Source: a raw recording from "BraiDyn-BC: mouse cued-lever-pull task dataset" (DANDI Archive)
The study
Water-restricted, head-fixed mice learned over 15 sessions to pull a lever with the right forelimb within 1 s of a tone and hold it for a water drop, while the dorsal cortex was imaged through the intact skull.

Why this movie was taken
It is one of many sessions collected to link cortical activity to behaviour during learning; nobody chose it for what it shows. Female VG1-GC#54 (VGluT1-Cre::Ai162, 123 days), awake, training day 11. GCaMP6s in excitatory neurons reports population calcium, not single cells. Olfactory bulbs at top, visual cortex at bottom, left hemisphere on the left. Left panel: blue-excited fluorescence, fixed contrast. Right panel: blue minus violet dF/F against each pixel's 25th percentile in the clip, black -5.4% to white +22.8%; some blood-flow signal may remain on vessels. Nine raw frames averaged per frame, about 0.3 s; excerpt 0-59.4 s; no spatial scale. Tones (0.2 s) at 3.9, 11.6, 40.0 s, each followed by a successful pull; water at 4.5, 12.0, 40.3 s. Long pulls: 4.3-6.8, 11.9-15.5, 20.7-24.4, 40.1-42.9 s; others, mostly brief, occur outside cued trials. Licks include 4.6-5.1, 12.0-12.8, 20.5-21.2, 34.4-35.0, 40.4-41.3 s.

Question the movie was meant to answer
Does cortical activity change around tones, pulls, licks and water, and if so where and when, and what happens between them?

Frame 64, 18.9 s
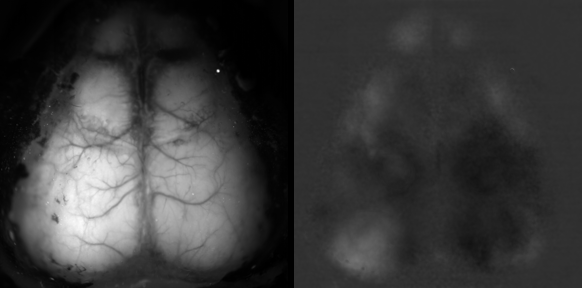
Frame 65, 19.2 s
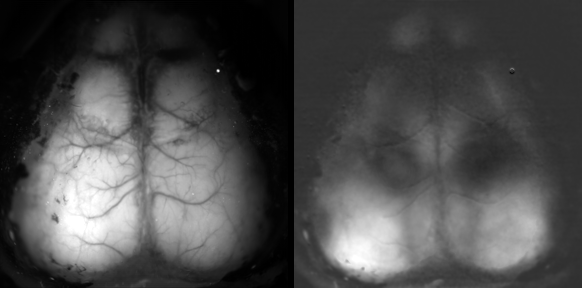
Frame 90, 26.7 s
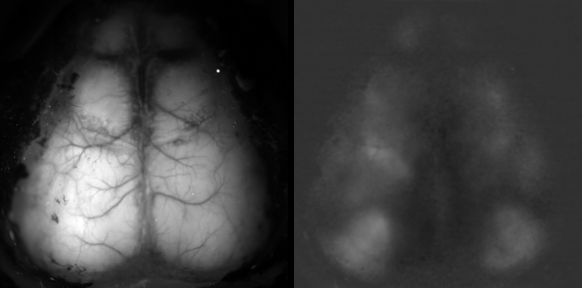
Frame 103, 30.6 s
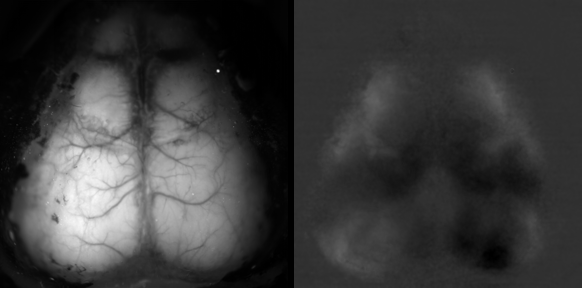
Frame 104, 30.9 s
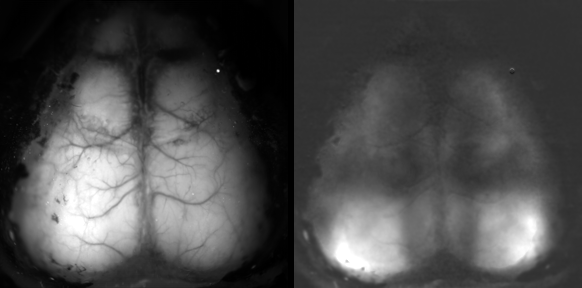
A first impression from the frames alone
Visual cortex switches from a deep bilateral low to a strong surge within about 0.3-0.6 s. Seen: visual cortex is far below baseline at 18.6 and 30.3 s. It is among the brightest areas at 19.2 and 30.9 s, with a sharp medial border against retrosplenial cortex at 30.9 s. The 57.0-57.3 s surge follows a broader low. Established: GCaMP6s rises quickly with synchronised spiking, and blood volume changes more slowly. Inference: this resembles a down-to-up transition confined to visual areas in an awake, task-performing mouse, either rebound from reduced firing or a thalamic burst. Two of the three surges come with a brief pull and lick, so a small movement could be the trigger. The surge at 27.6-27.9 s has no comparably deep low just before it, and other visual lows (22.5, 33.3 s) end without an immediate surge, so a low is neither necessary nor sufficient.

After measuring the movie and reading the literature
Sudden visual-cortex bursts, only sometimes after a lull
Both visual cortices of this mouse sometimes flare up together within about half a second; 2 of 4 such flares here followed a deep lull, but 0 of 11 in the other recordings did and most lulls ended without a flare, so the lull does not appear to cause the flare.

The claim's key test came out against it. Across six one-minute movies, narrow visual surges follow a low in 2 of 15 cases, which is what random timing gives (2.04 expected, p=0.62). The two cases are both in this clip (2 of 4, p=0.086); the other five movies give 0 of 11. Of the lows, 2 of 5 here and 1 of 27 elsewhere precede a large rise within 0.9 s. Using blue fluorescence alone gives the same answer. The tests that would settle mechanism (full frame rate, whole sessions, eye video, electrophysiology) could not be run.

What is seen is real but narrower than described. In an awake mouse in darkness, left/right visual signal goes from -4.4/-5.1% at 18.6 s to 17.9/12.1% at 19.2 s, and from -4.1/-5.4% at 30.3 s to 15.3/13.9% at 30.9 s. Violet barely changes during the rises and frame shifts are at most 0.05 px, so these are calcium events. The 57.3 s event starts from a modest low and is cortex-wide; the local ones include retrosplenial cortex. Part of the first low comes from violet subtraction, the lows are clipped at black, and baseline is the clip's own 25th percentile. Averaging blunts but could not create the sequence.

The local pattern recurs without a low. The 27.9 s surge starts at +1.0% and its map matches 19.2 s at r=0.97, while ordinary visual rises reach at most 0.85. In the same mouse at rest, 2 of 6 surges match at 0.94-0.98, above ordinary rises there (0.89); the other four do not exceed that range. The deepest low, 32.4-33.6 s, ends quietly.

Evidence the other way: the main clip shows more high peaks after lows than matched surrogates (0.25 vs 0.13, p=0.032, uncorrected), a trend appears in the same mouse's later rest (p=0.06), and main differs marginally from the other movies (Fisher p=0.056). A session-specific coupling is possible, and power is low.

The trigger is untested. All four main surges tested lie within 0.65 s of a pull onset (p=0.009, post hoc), but none of six resting surges do. Eye movement is a candidate, since V1 responds to saccades without retinal input.

The passages read of the source paper report lever-aligned averages, not these events. The nearest known result opened is spontaneous V1-retrosplenial oscillation in awake mice. What remains new is only a calcium example, two events in one mouse, so I score it low.

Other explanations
1. Down-to-up rebound, by disinhibition or thalamic burst (12%). For: two abrupt events, lows present in blue, p=0.032 and Fisher p=0.056 in main. Against: 0 of 11 surges elsewhere follow a low, 1 of 27 lows elsewhere leads to a large rise, the same map arises at 27.9 s without a low, the deepest low ends quietly. Silence cannot be shown from population calcium. The needed tests (full rate, many sessions, electrophysiology) could not be run.
2. Eye event as trigger: saccade, blink, or eyelid reopening with stray light (about 25%, overlaps with the best explanation). For: bilateral visual map; V1 responds to saccades with the retinae silenced. Against: darkness, light shield and opaque cement; the cited head-fixed saccade rate, 3.1/min, is somewhat below the 4 to 6 surges/min here. Untested: eye video not supplied.
3. Interictal-like events of GCaMP6 lines (about 8%). For: brief, bilateral, above 10%, about 0.1/s in the later rest movie. Against: published events are largest in antero-lateral cortex and smaller or infrequent in visual cortex; Slc17a7-Cre;Ai95 was 0/1 by electrophysiology. I found no Ai162 test in the passages read.
4. Blood flow or motion (under 3% for the surges): flat violet, frame shifts at most 0.05 px.

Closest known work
Nearest: PMC12894671 (passages opened), spontaneous 5-Hz bouts in V1 of awake mice with similar co-occurring oscillations in retrosplenial cortex; evoked cycles are strong depolarisation then hyperpolarisation. Same: spontaneous V1 plus retrosplenial events. Differs: voltage, rhythmic, faster than our 0.3 s bins. What is left as new: only a calcium example of single bilateral events, two preceded by a low.
PMC9534749 (passages opened): V1 responses to saccades without retinal input, from pulvinar, with suppression in the non-preferred direction. Differs: single units, eye tracking.
PMC5604087 (passages opened): interictal-like events in GCaMP6 lines, mainly antero-lateral.
PMC10089924 (passages opened): low- and high-frequency LFP states in awake mouse visual cortex, bi-hemispheric. Differs: states, not single events.
PMC5328594 (passages opened): cortical motifs in awake mice; thalamic spikes tied to cycles of cortical inhibition/excitation. Differs: spike-triggered averages.
PMC12632314, PMC4686423 (abstracts only): optogenetically induced local OFF/slow-wave activity, not spontaneous.

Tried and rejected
Low predicts surge, pooled: not found (2 of 15 vs 2.04 expected, p=0.62; blue 2 of 14 vs 2.37, p=0.71). Depth predicts rise: main rho 0.36, p=0.55, n=5; one other mouse rho 0.9, nominal p=0.04, n=5. Lever pull as necessary trigger: rejected, 0 of 6 at rest. Blood, motion, duplicates: rejected for surges.
PROCESSING: nine-frame averaging cannot create a bilateral low then surge, but it blunts peaks, hides order below 0.3 s and any 5-Hz rhythm; both low and surge survive a further two-frame rebinning. The 25th-percentile baseline makes 'below baseline' mean only low for this clip (18.6 and 30.3 s lie at its 3.0 and 1.5 percentiles; 32.7 s is the minimum). Blue-minus-violet deepens the first low; display clipping hides depth. The 60 s excerpt was not chosen for this event, but few events and an edge surge at 0.3 s without usable history limit counts. Event thresholds (prominence 10, width at most about 1.1 s, low -2.5) were set after seeing the data. Not possible: full-rate timing, whole sessions, eye/face/pupil triggers.

